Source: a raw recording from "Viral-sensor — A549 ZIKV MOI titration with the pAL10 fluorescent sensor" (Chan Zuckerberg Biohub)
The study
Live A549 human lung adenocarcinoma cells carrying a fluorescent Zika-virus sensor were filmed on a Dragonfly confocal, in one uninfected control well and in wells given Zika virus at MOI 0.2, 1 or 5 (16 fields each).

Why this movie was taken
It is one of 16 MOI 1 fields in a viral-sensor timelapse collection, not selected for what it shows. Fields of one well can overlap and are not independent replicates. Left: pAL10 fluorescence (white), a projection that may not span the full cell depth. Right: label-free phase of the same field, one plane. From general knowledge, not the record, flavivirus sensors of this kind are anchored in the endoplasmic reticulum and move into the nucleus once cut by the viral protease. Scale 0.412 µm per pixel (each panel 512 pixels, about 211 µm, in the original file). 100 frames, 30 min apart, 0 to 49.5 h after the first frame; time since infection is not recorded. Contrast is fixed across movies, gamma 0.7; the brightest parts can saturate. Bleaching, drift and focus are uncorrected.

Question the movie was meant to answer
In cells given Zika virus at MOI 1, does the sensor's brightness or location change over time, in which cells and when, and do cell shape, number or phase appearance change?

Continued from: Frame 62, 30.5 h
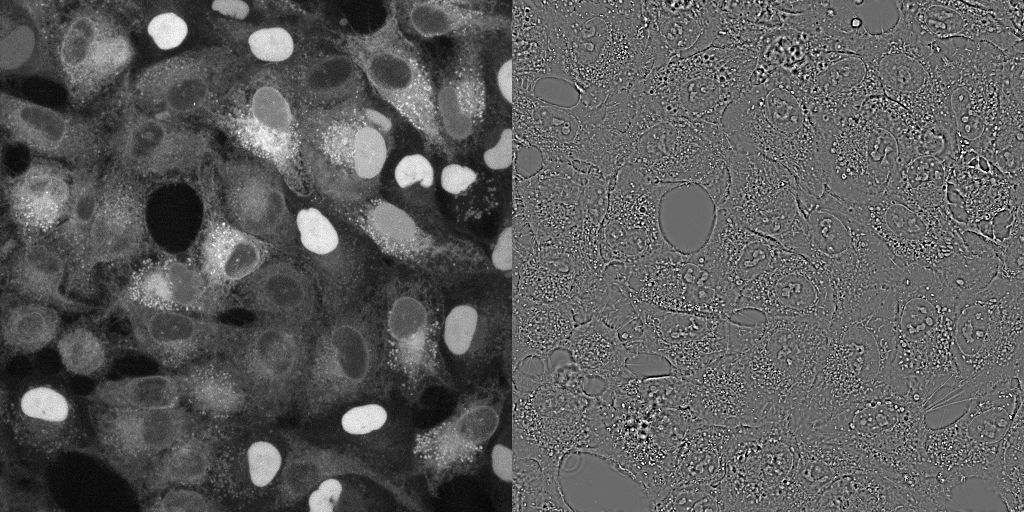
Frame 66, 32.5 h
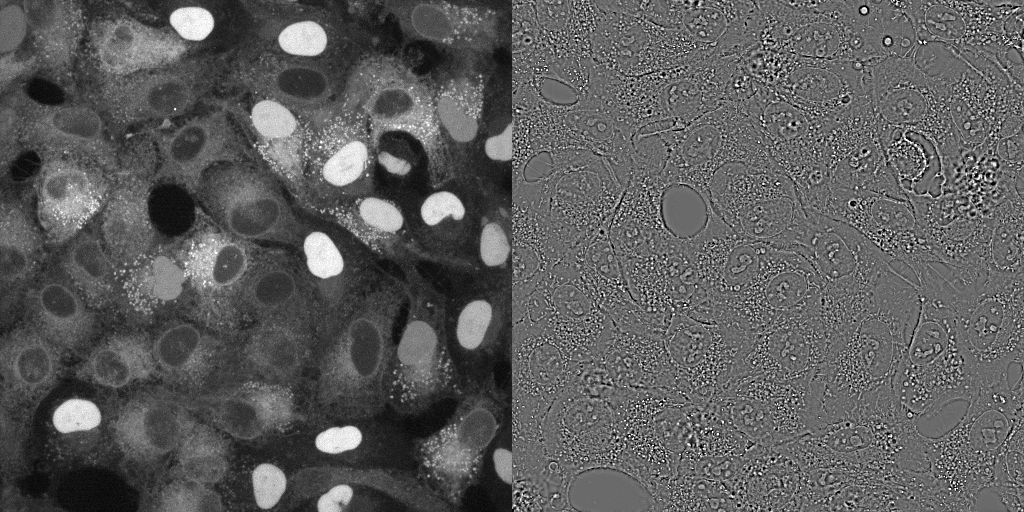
The second wave of viral protease activity strengthens while an early responder dies beside it. In the puncta-rich cell right of centre, the nucleus brightens steadily and becomes compact as its cytoplasm dims, and the nuclei of the upper bright daughter and the bright cell above it now outshine their cytoplasm. The cell below and the lobed upper-right cell also lose their rims. Beside the central gap, a granule-laden cell joins them, its nucleus evenly filled by 32.5 h. That cell and the cell below are sisters, born at about 22 h, and they fill within about an hour of each other. The adjoining lower bright daughter greys and then returns to a dark, rimmed nucleus; many other nuclei are also dark and rimmed, so focus cannot explain the filling.

At the upper right, the neighbour of the notched responder shrinks its filled nucleus by 31.5 h, breaks it into round bodies at 32 h and loses them by 32.5 h, as phase shows a coarse clump spreading into granular debris. Nuclear fragmentation suggests apoptosis, but does not prove it. Clear bodies surrounded this cell beforehand, so vacuolation may have preceded its death.

Nearby, a sensor-poor cell, probably the narrow-nucleus responder, dims at 31–31.5 h, shows a filled nucleus again by 32 h and gains a thick refractile border, possibly contracting.

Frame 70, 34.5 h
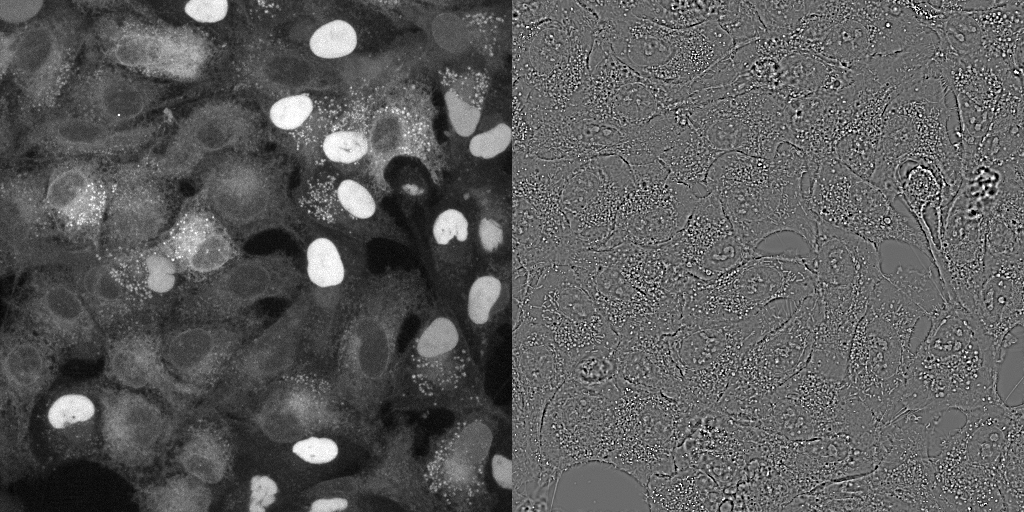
A sensor-poor responder at the upper right is contracting: its thick refractile border tightens into a small rounded body on a long trailing process, while its filled nucleus shrinks and dims to a remnant by 34.5 h. This could be early death with leakage, but no rupture is visible, and the same nucleus probably dimmed and returned at 31–32 h, so it may again be lifting out of the imaged depth as the cell rounds. Withdrawal of this part of the sheet may help open the new gaps below, while neighbours close the older central hole.

Nuclear damage or remodelling spreads among other long-standing responders: the notched nucleus develops a deeper, lobed indentation, the right-edge nucleus becomes smaller and ragged, and a bottom-edge nucleus turns irregular. The debris of the cell that died by 32.5 h gathers into a compact clump.

Second-wave cells keep bright nuclei, and their remaining cytoplasmic sensor is increasingly confined to puncta. The newly filled granule-laden cell stays filled as its nucleus becomes notched. The punctate lower-right cell's nucleus loses contrast with its cytoplasm, a tentative new responder. The rimmed cell among the bright nuclei greys but darkens again at 34 h, so viral protease activity is not established there.

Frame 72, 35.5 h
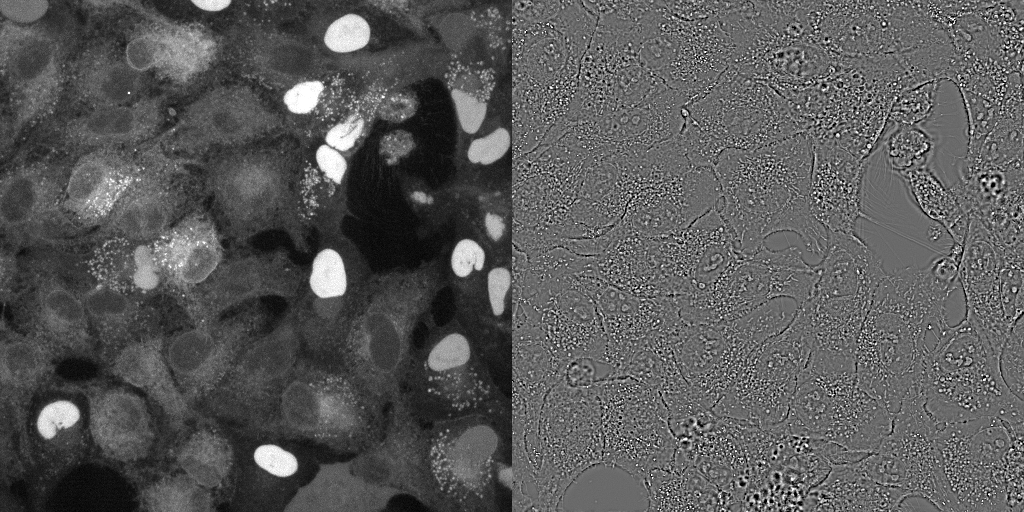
The puncta-rich cell among the bright nuclei, whose infection was uncertain, now appears to divide. Its dark, rimmed nucleus gives way by 35 h to a rounded body with sensor-free central zones, probably chromosomes. By 35.5 h it is two blebbing bodies, with fine fibres, probably retraction fibres, left across the bared space. They are probably daughters, but fragmentation is not excluded until they respread. The large new gap therefore comes mainly from this rounding, alongside the neighbouring responder's contraction. That responder has stretched into a narrow granular body, its nuclear remnant still faintly holding sensor.

A long-standing responder at the bottom edge probably dies: its irregular nucleus loses its signal by 35 h as a coarse refractile clump appears and grows. Its bright neighbour behaves differently. By 35.5 h its nucleus is gone while sensor fills its whole cell evenly, so the nuclear envelope has opened; mitosis or rupture could do this.

Among second-wave cells, the granule-laden cell's notched nucleus narrows into two lobes, while the three upper nuclei crowd together and become more compact. The punctate lower-right nucleus remains evenly filled without a clear rim, strengthening its tentative protease call.

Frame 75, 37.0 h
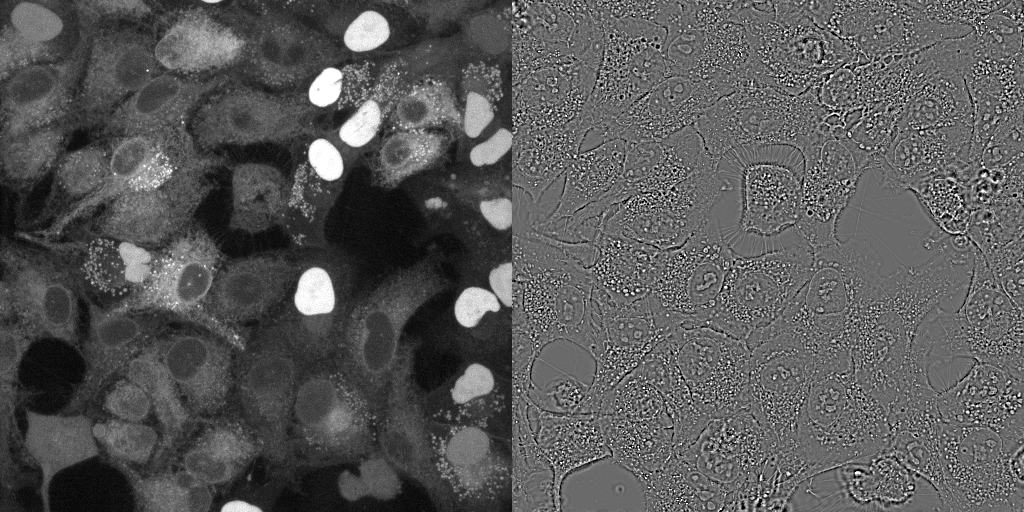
Cells without detectable viral protease activity keep dividing, while two responders have lost the barrier that kept freed sensor in the nucleus. The uncertain puncta-rich pair respreads and regains dark, rimmed nuclei by 37 h, so it was a division, not fragmentation. Two cells on the left also round with sensor-free central zones at 36 h and leave daughters, and a central cell at 37 h is rounded on radiating retraction fibres with a small dark central zone, probably entering mitosis.

The lower-left responder's nucleus shrinks at 36.5 h; by 37 h that bright nucleus is gone and a drawn-in, tailed cell there is evenly filled with sensor. Nuclear envelope rupture would do this, though mitotic breakdown is possible. The evenly filled bottom-edge cell rounds on retraction fibres at 36.5 h and is constricted into unequal lobes by 37 h, which favours division over death. The contracted upper-right cell's nuclear remnant fades to specks at 36.5 h but returns by 37 h, so its dimming is not a reliable sign of death. The bottom-centre cell's nucleus loses its rim at 36.5–37 h, but is not yet brighter than its cytoplasm.

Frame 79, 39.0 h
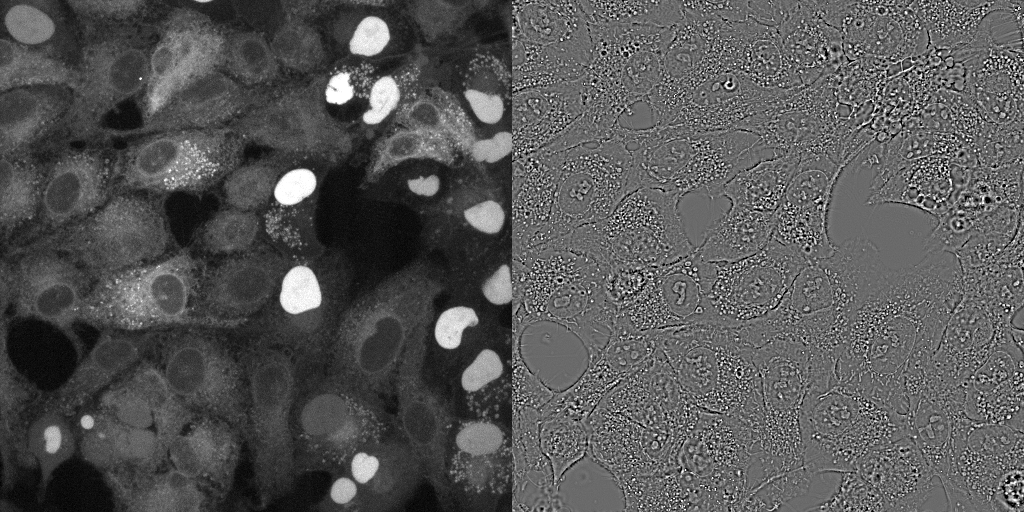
Cells with active viral protease can still divide. At the bottom edge, the uniformly sensor-filled, lobed cell is two rounded bodies by 37.5 h, and by 38 h each has a compact nucleus that brightens as its cytoplasm dims. The lower-left cell rounds and phase shows two bodies by 38.5 h; at 39 h one has a bright nucleus and the other only a tiny spot. Mitotic envelope breakdown followed by re-import of freed sensor fits both better than rupture, less securely in the lower-left cell. The central mitotic cell also leaves two daughters, dim and without filled nuclei. The contracted upper-right cell respreads among clear, vacuole-like bodies as its nucleus enlarges and brightens.

New cells respond too. The bottom-centre nucleus, rimmed at 36 h, brightens slowly to match its cytoplasm by 39 h, and the two daughters born on the lower left at 36.5 h from a dark-nucleus cell are losing their rims.

The left granule-laden responder, by contrast, loses its nuclear signal and puncta by 37.5–38 h as its body contracts to a coarse clump, probably dying. Two upper nuclei become ragged or bent around a rounded sensor-free region, possibly a vacuole, consistent with cytopathic remodelling.

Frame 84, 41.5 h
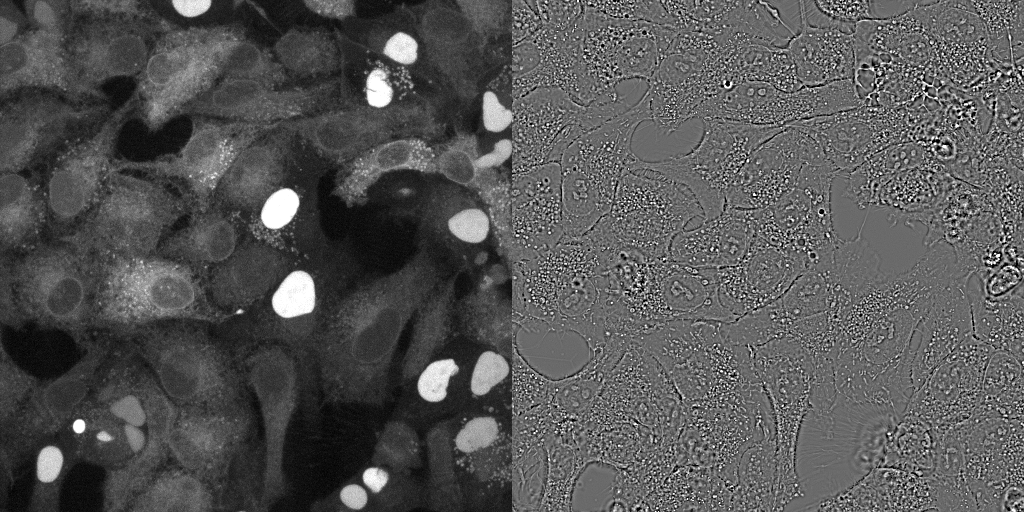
Long-standing responders keep dying, with two losing their nuclear sensor abruptly in 2.5 hours. The bent upper nucleus, that of the upper bright daughter, vanishes between 39 and 39.5 h, about nine hours after it filled, leaving dim round bodies beside coarse, dark granules in phase; such abrupt loss fits membrane rupture. A right-edge nucleus breaks into round bodies at 40 h and fades as its cell forms a refractile clump, suggesting apoptosis. The vacuole-rich upper-right cell also dims, its nucleus a speck by 41.5 h, but phase shows no collapse and this nucleus has dimmed and returned before, so it is probably leaving the imaged depth.

The lower-left daughter's nucleus enlarges into a filled oval, supporting division with re-import of freed sensor. Its presumed sister fills only a small, irregular nucleus, perhaps a failed daughter, near a dense round body of unclear origin. Beside them, both daughters of the dark-nucleus cell that divided at 36.5 h now have nuclei nearly twice as bright as their cytoplasm, so they are new responders. The bottom-centre responder disperses its nuclear sensor by 41 h and rounds on radiating retraction fibres, probably entering mitosis, though death is possible. The bright punctate neighbours keep their rims.

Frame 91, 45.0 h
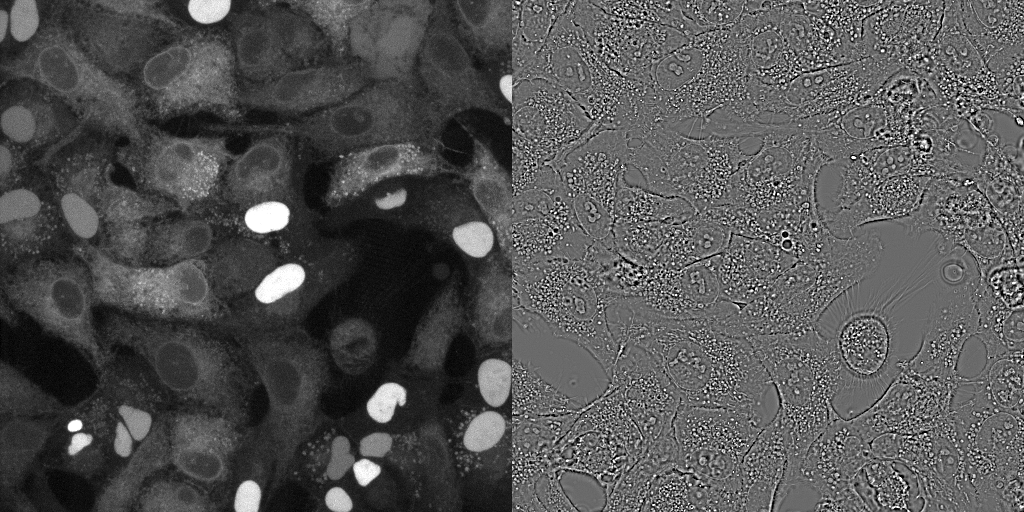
Viral protease activity is reaching cells that until now kept the sensor in their ER, fitting continued spread. On the left, a nucleus rimmed at 41.5 h loses its rim by 42.5 h and by 45 h is nearly twice as bright as its cytoplasm; a left-edge neighbour does the same while nearby nuclei remain dark and rimmed. The lower-left pair of daughter nuclei also brightens further, strengthening that call.

The bottom-centre responder did divide: two nuclei appear by 42 h, then brighten among scattered puncta, as expected if freed sensor is re-imported. Protease-negative cells still cycle. A left-side cell rounds at 42 h and is two daughters half an hour later, and the broad central cell retracts to a tail at 44.5 h and by 45 h is rounded on fibres around a sensor-free bar, probably chromosomes. That retraction opens the large gap.

At the upper right, the vacuole-rich responder's nucleus is back at full size by 42 h and stays bright, so it is alive despite its earlier fading. The ragged nucleus, by contrast, vanishes between 42 and 42.5 h as space opens there, probably death. Its companion's sensor disperses through the cell by 45 h; mitotic envelope breakdown and rupture are both possible.

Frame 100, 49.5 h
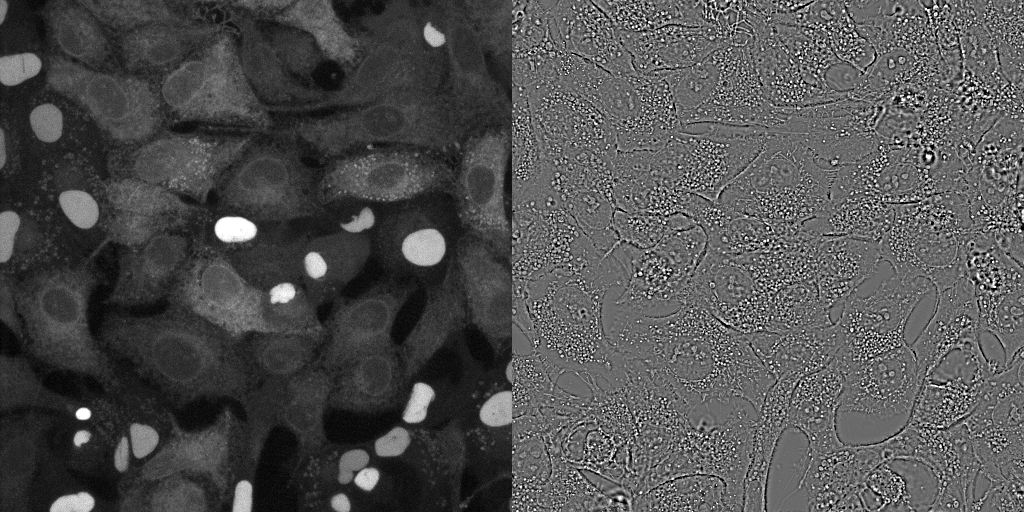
A cell with active viral protease completes another division, which shows how nuclear sensor loss can be temporary. One of the two brightest central nuclei disappears by 46 h as sensor floods its whole cell, fitting mitotic envelope breakdown. The cell draws in, leaving a sensor-filled tail fragment that detaches and shrinks, and separates by 48 h. By 49 h both daughters have small bright nuclei in dimmer cytoplasm, as expected from re-import of freed sensor; one is lobed, so division may have been imperfect. The upper-right cell with dispersed sensor also regains one compact, bright nucleus by 48 h, favouring mitotic exit over rupture, though no clear second daughter appears.

Protease-negative cells divide too: the rounded central cell, a dim neighbour and an upper-left cell leave daughters that regain rimmed nuclei and help close the gap. No new filling is convincing. At the end many cells, including the punctate upper-right cell, still keep their sensor largely in the ER, so detectable infection remains incomplete.

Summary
Zika protease, made at the ER, probably cuts ER-anchored pAL10 and frees its fluorescent part to enter the nucleus, so each cell reports its own infection. At 0 h the sensor marks ER and nuclear rims in healthy, spreading cells, which divide repeatedly through 10.5 h. Nuclei begin filling at about 12–13 h, and more cells follow through 21 h. Their cytoplasm dims to residual puncta, and some nuclei become kidney-shaped or notched, probably pressed by remodelled ER. From 25 h some responders lose nuclear sensor and collapse into coarse clumps; further losses follow at 27.5 h and 32–42.5 h. One upper-right responder shows that fading alone is not death: its nucleus nearly vanishes several times, yet is bright at the end. A second group fills from 29–32.5 h and others at 37–45 h, fitting spread of progeny virus, although slow primary infections are possible. Protease-negative cells keep dividing and closing gaps, and several responders also divide. At 49.5 h, filled nuclei coexist with many rimmed, dark ones.

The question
Partly answered. The sensor changes location: rimmed, dark nuclei at 0 h become filled ones in a subset of cells by 16.5 h, more by 26.5 h, with cytoplasmic depletion and bright nuclei clear at 35.5 h. Timing varies by cell. Absolute brightness is less secure because of saturation, bleaching and focus. The population grows from islands to a nearly continuous sheet despite losses. Phase shows clear bodies (19–28.5 h) and coarse, collapsing cells (from 25 h), usually after filling; many responders remain spread for hours. Two uninfected fields, sampled across the same period, keep rimmed nuclei and lack these bright filled ones, which supports a viral cause for the filling. One of them does carry a coarse clump, so a clump without sensor loss is not proof of viral death. Without an independent viral marker or infection time, infected fraction and absolute delay remain unknown.

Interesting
1. Responders divide. Nuclear sensor disperses, cells separate, and paired nuclei refill (37–39, 41.5–45 and 46–49 h). In other work Zika tends to arrest cells in S phase, but the few mitotic infected cells looked normal (PMC8699624). Protease activity may therefore not block mitosis, and division could pass infection to daughters. Confidence is high for the last division, lower for the lower-left one. Test with a chromatin marker, viral RNA or envelope staining, and lineage tracking against uninfected cells.

2. Sister cells do not share one fate. Of the bright sisters born at about 13 h, the upper fills from 29.5 h and is lost by 39.5 h, while the lower keeps a rimmed nucleus to 49.5 h despite gathering puncta. The sisters of a punctate cell born at about 22 h instead fill within about an hour of each other near 31 h, and one collapses at 37.5 h. Infection after birth would explain the first pair; inheritance or shared local virus could explain the second. The tracks are fairly secure, but these are two pairs. Compare sister and unrelated-neighbour onset times across fields, adding neutralising antibody after entry to block spread.

3. Nuclear deformation is partly reversible: a kidney-shaped nucleus smooths by 28.5 h, and clear bodies beside another responder shrink. Zika's perinuclear ER compartment bends nuclei into bean shapes in other cells (PMC8699624), so it or vacuoles may push on nuclei before death without committing the cell to it. Confidence is moderate for the reversal, low for the mechanism. Image ER, lamin and double-stranded RNA in three dimensions, with a macropinocytosis tracer and a death dye.

